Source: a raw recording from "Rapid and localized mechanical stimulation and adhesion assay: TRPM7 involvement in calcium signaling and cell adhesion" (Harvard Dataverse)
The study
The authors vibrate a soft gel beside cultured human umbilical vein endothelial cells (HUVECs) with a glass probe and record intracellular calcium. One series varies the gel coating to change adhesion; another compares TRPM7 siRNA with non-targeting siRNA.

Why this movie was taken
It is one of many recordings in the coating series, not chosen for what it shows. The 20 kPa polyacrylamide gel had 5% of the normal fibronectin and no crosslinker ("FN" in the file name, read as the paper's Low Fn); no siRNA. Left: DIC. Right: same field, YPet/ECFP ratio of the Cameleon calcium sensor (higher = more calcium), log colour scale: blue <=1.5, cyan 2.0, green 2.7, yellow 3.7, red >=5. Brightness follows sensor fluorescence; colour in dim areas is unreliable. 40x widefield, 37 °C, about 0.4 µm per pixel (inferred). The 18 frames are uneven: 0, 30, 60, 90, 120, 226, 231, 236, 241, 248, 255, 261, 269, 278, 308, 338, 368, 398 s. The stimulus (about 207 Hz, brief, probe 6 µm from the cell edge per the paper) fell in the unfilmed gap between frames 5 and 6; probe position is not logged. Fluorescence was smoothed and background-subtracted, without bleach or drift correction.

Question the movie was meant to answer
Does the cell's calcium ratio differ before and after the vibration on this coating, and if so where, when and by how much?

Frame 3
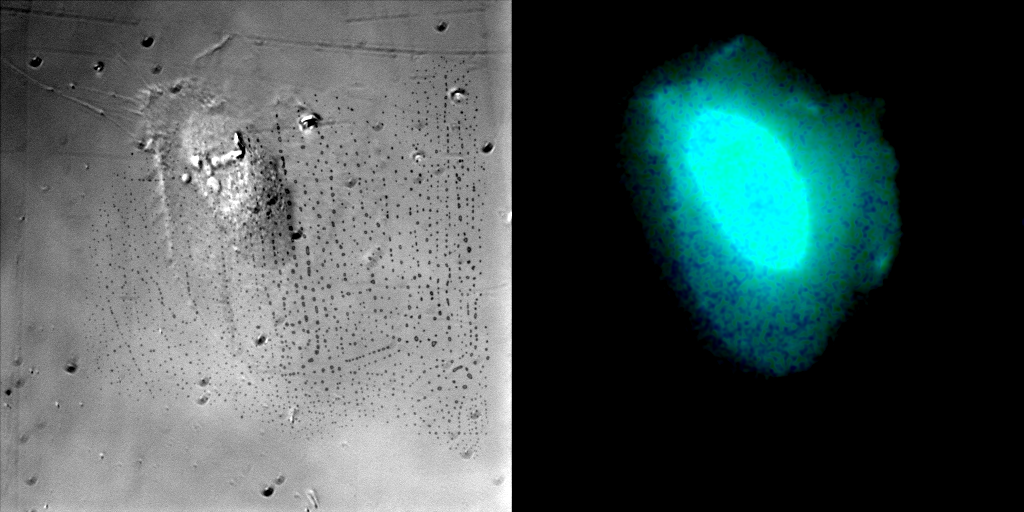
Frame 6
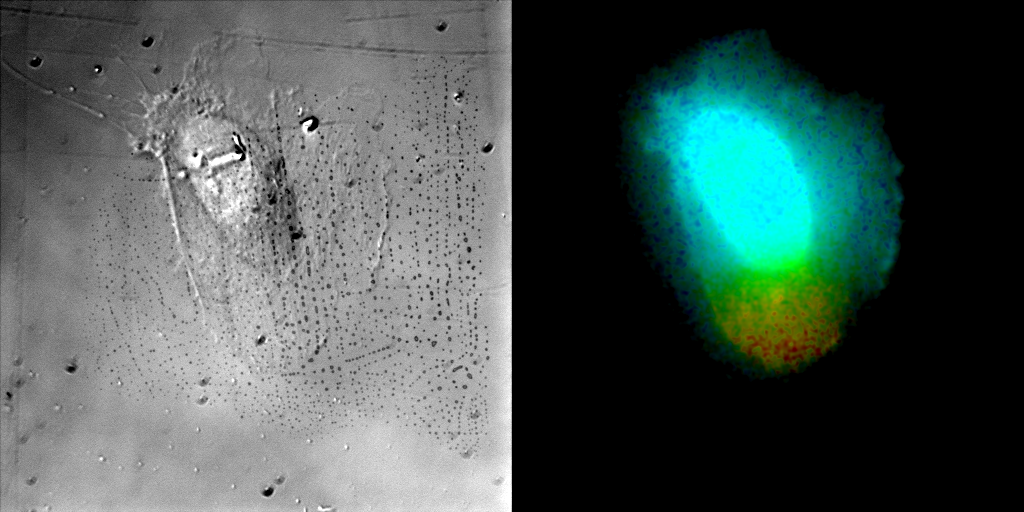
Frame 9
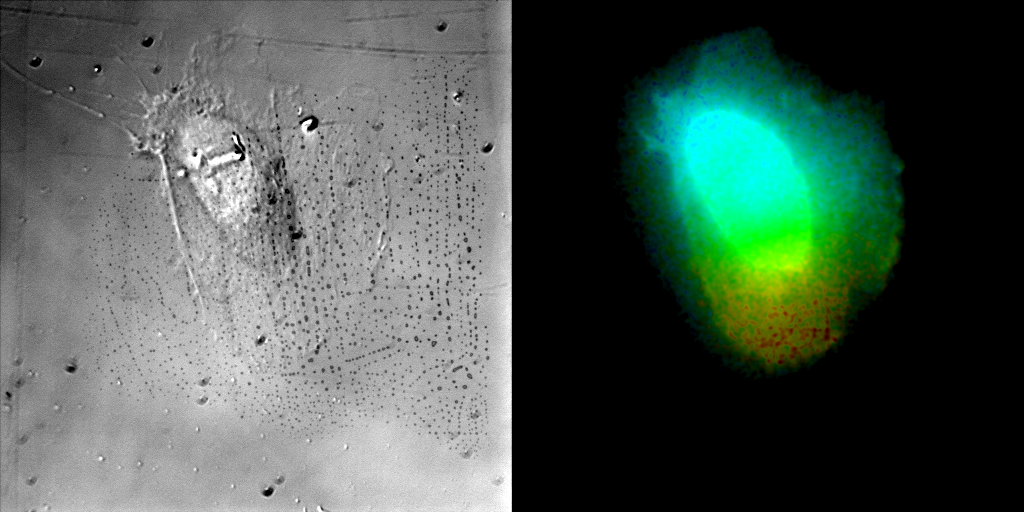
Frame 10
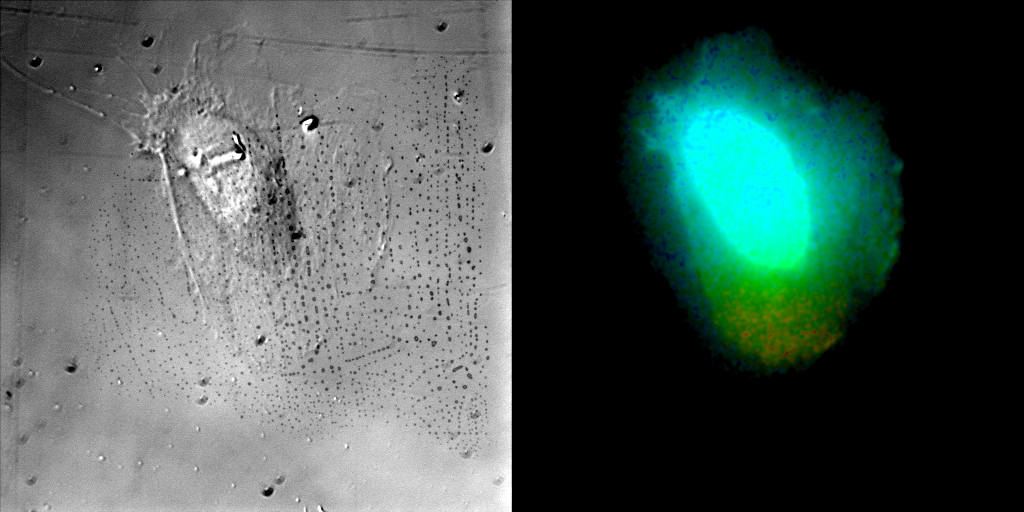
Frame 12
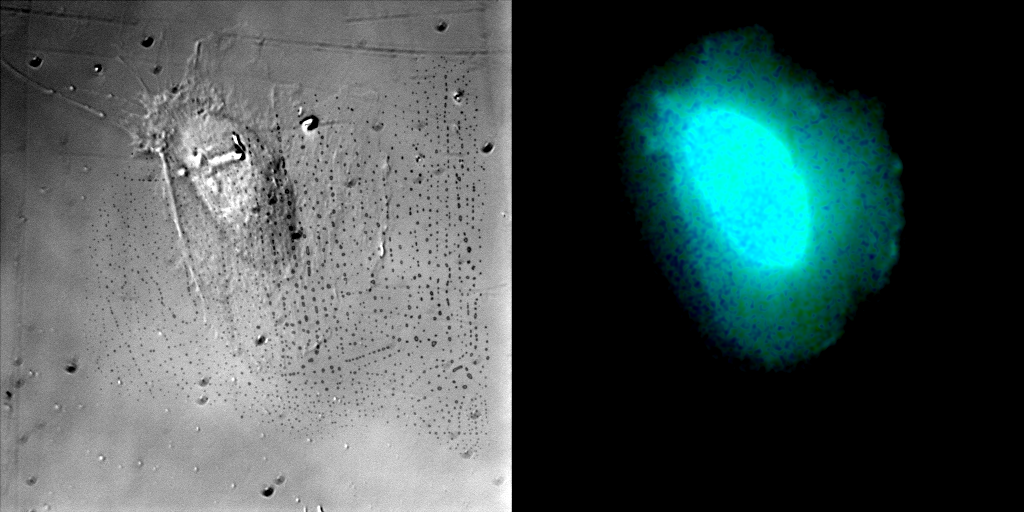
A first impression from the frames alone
Calcium front enters the thick cell body, stalls partway, then retreats without becoming cell-wide. Seen: the first post-gap frame shows a high ratio filling the lamella at one end. By 231-236 s a steep, nearly straight transverse gradient lies across the lower part of the body while the far end stays near 2.0. The front slows (about 15 µm in the first 5 s, then about 6 µm, per the notes) and withdraws by 248 s. Established: IP3 receptors are co-activated by calcium and can turn a strong local rise into a regenerative wave. Inference: this rise stayed below that threshold, because of low IP3, a poorly filled ER, strong buffering and pumping, or entry alone with little release. Low fibronectin engagement could favour this by weakening integrin-phospholipase C signalling, but the notes report a similar local transient in a fully coated cell, so coating is not shown to be the cause.

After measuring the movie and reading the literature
Calcium rise stays at one cell end
In this one cell, after the gel beside it was shaken, calcium rose strongly at one end, spread to about the middle within ten seconds while slowing, and faded within about 35 seconds with almost no response at the far end, which is a kind of local response this laboratory had already described.

The calcium front is real in this one cell. Before the stimulus the sensor ratio is flat at 2.03. When imaging resumes at 226 s one end is already high. Over 10 s the high zone grows from 22% to 48% of the cell, and its contour moves 15.8 µm, then 5.8 µm, per 5 s. At its deepest it is about 59 µm into a 136 µm cell. It is receding by 241 s and near baseline by 261-269 s. The far end changes by at most about 0.04, barely outside its own baseline scatter, so a trace response cannot be ruled out. Smoothing and widefield blur could soften the gradient but not make a front move 20 µm.

Four of the six cells examined responded, and 0 of 4 was global by the 2011 laboratory criterion. Confinement varied: in one low-fibronectin cell the far third later rose by 0.16. Both responding cells on full fibronectin were local, so low coating is not required; six cells cannot say whether it matters. A clear advance was seen in 1 of 4 responders. The fully coated cells were already at peak when imaging resumed.

Why it stops is untested. No ER, IP3 or calcium-removal data exist here, and the best available test went against the simplest reading. Diffusion from the lamella alone fits poorly at usual buffered rates. Entry spread over the stretched end, without feedback, reproduces the advance in its best setting but not the retreat. Adding calcium-dependent release improved most fits (0.066-0.124 against 0.109-0.137 rms), at the cost of three parameters that could also stand in for nonlinear removal or sensor response. Calcium was therefore probably supplied within the front region, either by broad entry (about 50%) or by limited amplification that failed (about 40%). The first reader's sub-threshold idea is possible, not shown; low IP3 or a poorly filled ER is speculation.

The biology is largely known. The source paper describes a transient rise near the probe that weakens with distance, probably shown in its Fig 3. The same laboratory's 2011 paper, PMC3203865, named local responses and made them the majority by depleting the ER or blocking phospholipase C. A front that spreads fast, slows and fades is reported in wounded cells. What is left is one cell's front kinetics and an open question about its calcium supply. Interest is low.

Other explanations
1. Abortive, calcium-amplified (IP3-receptor) release: about 40%. For: feedback term improves most model fits and slow passive spread is insufficient. Against: two of eight feedback fits gave no useful gain (0.124 and 0.119 against 0.124), no ER or IP3 readout, and extended entry also produces the advance. The reader's sub-threshold idea sits here; it is neither shown nor excluded.

2. Entry spread over the stretched end without amplification: about 50%. For; strain is reported largest near the probe. Against: retreat poorly fitted and worse rms than feedback models.

3. Membrane wound that reseals, as the entry route within either: about 10%. For: wound signals spread fast then slow, with a maximum at closure. Against: mid-lamella sensor brightness is 118, 106 and 118 in frames 1, 12 and 18, so no lasting loss there. The outermost band did fall, 47 to 11-18, which edge retraction could also give. Not excluded.

4. Low fibronectin as cause: below 10%. 2 of 2 responding full-FN cells are also local. Six cells cannot test coating frequency.

5. Focus, motion, noise or display artefact: below 2%; front change is about 100 times baseline SD and reverses.

6. Thick body dilutes the spread: untested in effect; the brightness proxy did not improve fits but saturates in the body.

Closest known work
Nearest: PMC3203865 (opened, passages read). Same laboratory, HUVECs, Cameleon sensor and 20 kPa gel, lateral vibration. Defines local and global responses (controls 20% local, 80% global); thapsigargin, U73122, Gd3+ and ML-7 give mostly local ones. Same: the local response and the idea that without PLC or ER release it stays local. Differs: mostly global controls, full coating; no front tracking in the passages read. Left as new: only the front positions over time in one cell.

PMC4422584 (source; opened, passages read): states local rise with weaker distant response; no front kinetics.

PMC7895973 (opened, passages read): laser-wounded MCF7 cells, fast then slowing spread and decline, modelled with influx, diffusion 27 µm2/s and removal. Different cell and injury.

PMC1885971 (opened, passages read): inward calcium spread in snail neurones, apparent D about 90 µm2/s, no regeneration. Different cell and stimulus.

PMC4300085 (opened, passages read): abortive and propagating IP3-receptor waves, model; cites abortive waves in Xenopus oocytes just below the IP3 threshold.

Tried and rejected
1. First diffusion run timed out after one fit; redone.
2. Diffusion from the lamella boundary alone: did not fit at D=20; several linear and Rmax 6 fits ran to meaningless unbounded values.
3. Extended source without feedback: D not identifiable between 5 and 65 µm2/s.
4. Feedback test added on recheck: mostly better fits, so my first leaning (non-regenerative, 75%) was lowered to about 50%.
5. Coating as cause: 2 of 2 responding full-FN cells are also local.
6. A small late green patch at the top edge in frame 18 was not pursued.
7. Searches on fibronectin and on wound spread gave no nearer match for this stimulus.

